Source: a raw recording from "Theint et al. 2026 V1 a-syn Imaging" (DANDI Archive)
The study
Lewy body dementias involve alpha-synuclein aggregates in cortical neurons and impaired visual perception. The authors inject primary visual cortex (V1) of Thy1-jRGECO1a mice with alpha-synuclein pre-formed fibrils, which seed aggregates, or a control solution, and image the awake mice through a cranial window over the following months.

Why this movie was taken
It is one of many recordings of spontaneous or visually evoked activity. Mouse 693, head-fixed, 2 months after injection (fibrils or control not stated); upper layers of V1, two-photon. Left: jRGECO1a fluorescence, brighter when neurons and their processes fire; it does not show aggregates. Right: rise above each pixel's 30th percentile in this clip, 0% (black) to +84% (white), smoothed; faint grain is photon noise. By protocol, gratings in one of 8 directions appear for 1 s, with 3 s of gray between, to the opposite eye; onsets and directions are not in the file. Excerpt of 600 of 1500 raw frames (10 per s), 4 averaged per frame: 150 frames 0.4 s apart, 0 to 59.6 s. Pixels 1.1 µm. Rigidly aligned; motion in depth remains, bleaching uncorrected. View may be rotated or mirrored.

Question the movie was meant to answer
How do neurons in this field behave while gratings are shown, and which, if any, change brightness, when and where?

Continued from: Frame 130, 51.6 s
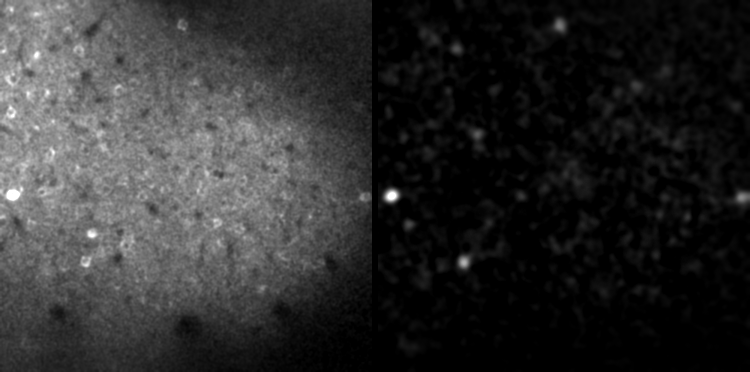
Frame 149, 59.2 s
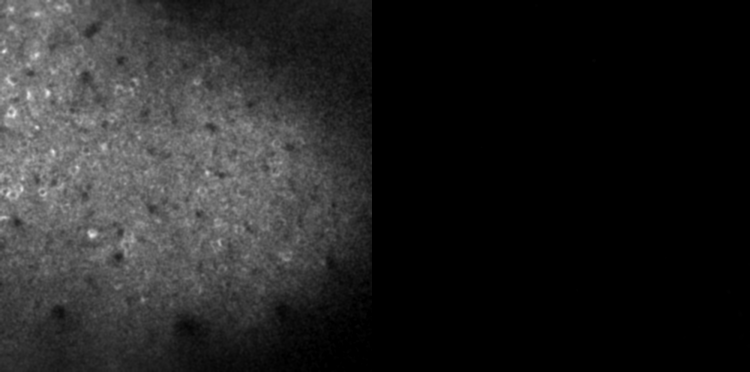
Excitatory neurons right of centre and then in the right half fire in clusters, a few upper cells take over, and the whole field dims. At 52.4 s several somata right of centre rise with their surrounding neuropil while a top-edge soma fires to 52.8 s. The left-edge neuron is a dim ring near baseline by then, so its bout has ended. At 55.2 s five right-hand somata rise with their neuropil, and the soma just below the steady filled cell is raised again. One of the five stays raised to 56.0 s and leaves a weak trace at 56.8 s, too long for one burst, so it probably kept spiking.

From 57.2 s a soma toward the top fires strongly, joined by an upper-left soma by 58.0 s, as raised neuropil switches to the left. The right-then-left alternation matches earlier cycles: left surges at 46.4, 50.0 to 50.8 and 58.0 s are 4 or 8 s apart. Regional visual drive explains that better than tilt.

The image darkens from 58.4 s, and at 59.2 s even the noise grain falls below baseline and the steady filled cell dims although many rings stay visible. Synchronous silence cannot plausibly do this; a field-wide loss of collected light is likelier, so this frame says little about firing.

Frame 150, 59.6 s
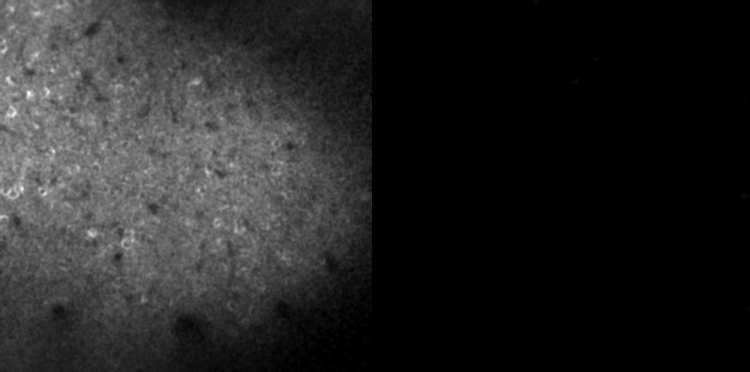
Excitatory neurons give almost no readable sign of firing as the clip ends, because the field-wide loss of light seen at 59.2 s persists. Neuropil and nearly every soma are still below their own baselines, so this is not evidence of cortical silence. The steady filled cell dims further than its surroundings, and beside it a blurred group resolves into a sharp hollow ring. A small focal change may therefore accompany the light loss, though its cause is not visible.

One soma toward the top changes from a ring to a fuller, brighter shape and barely exceeds baseline, as does a spot at the right edge. Weak firing is possible, but refocusing could explain both.

Across the minute, small, changing groups of neurons fired, some repeatedly, and part of this followed a 4 s rhythm. Relative to the lower right, upper-left neuropil rose 1.6 to 2.8 s into 14 of 15 successive 4 s cycles counted from the start of the clip, and 11 of 63 cells examined kept the same period, where chance would give about one. Gratings are the likely cause. Exact onsets and directions remain unknown, so tuning cannot be read, and nothing here reveals any effect of alpha-synuclein.

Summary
Layer 2/3-like excitatory neurons in V1 fire sparsely. Spikes admit calcium, jRGECO1a brightens, and the signal fades as calcium clears. Over this minute, small sets of cells took turns instead of firing as one population. Lower-right neighbours rose near 3.6 and 5.2 s, and a bottom soma was raised from 8.8 to about 10.4 s. The top-edge neuron fired in bouts, including 21.6 to 23.2 s and 24.8 to 28.4 s. Lower-right cells dominated at 15.2 to 16.8 s, 24.0 to 26.4 s and 32.8 s. A left-side group fired at 46.4 s, and two of its somata joined a larger left-side group from 50.0 to 50.8 s, which contracted mainly to the left-edge neuron by 51.6 s. A right-hand cluster followed at 55.2 s.

The field also darkened as a whole, as at 10.8, 31.2, 34.8, 42.8 and 47.2 s, by about 10% within 0.4 to 0.8 s. Dim margins, neuropil and the steady filled cell dimmed by similar shares, and vessels and rings kept their places. Changes in collected light probably explain most of this, with coherent neuropil activity perhaps adding; a large depth shift is not supported. The darkness at 59.2 to 59.6 s is the extreme case, not silence.

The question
The movie answers this in part. It shows which somata changed brightness, where and when; rises of 40 to 80% in single somata far exceed the field-wide swings.

Part of the activity follows the 4 s grating period. Upper-left neuropil rises relative to lower-right neuropil 1.6 to 2.8 s into each 4 s cycle of the clip, in 14 of 15 cycles. Of 63 cells examined, 11 keep that period, where chance would give about one. The ring left of centre fires at 6.0 to 6.4, 26.0, 30.4 and 42.0 to 42.4 s, all on one phase, and the lower-right ring is quietest then. The same measures find 19 of 56 and 20 of 60 cells in two other mice viewing gratings, and none of 58 in this mouse before a black screen at 5 months. Gratings are therefore the likely drive for a minority of cells and for the regional neuropil. Image position and focus show no such rhythm.

Which phase is grating onset is unknown. The rhythm first suspected from groups at 1.2, 5.2 and 37.2 s is not general: new rises across all cells show no preferred phase. Tuning and any alpha-synuclein effect cannot be read.

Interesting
First, upper-left and lower-right V1 alternate within the 4 s cycle. The gratings may drive one part of the visual map, or regions may differ in onset, offset or suppressed responses. I am fairly sure of the rhythm, unsure of its cause. Aligning to stimulus times and mapping retinotopy would test it.

Second, a few neurons stay raised or return in bouts, notably the top-edge, left-edge and lower-right cells. In other Thy1-jRGECO1a mice the signal halves in 110 to 180 ms on average [PMC6181368], so rises lasting seconds imply repeated spiking, from grating preference, behavioural drive or increased excitability. Running and pupil records, and control against fibril-injected mice, would separate these.

Third, the filled soma at lower left shows no clear transient, but its core often reaches the display ceiling, so small ones could be hidden. High expression, chronically high calcium or indicator trapped in lysosomes, which occurs in these lines [PMC6181368], are possible. My confidence is low. Depth stacks, unclipped data and later histology could decide. A calcium-insensitive reference label would likewise separate light loss from neuropil activity, which is coherent over at least 200 µm in mouse V1 [PMC5519560].

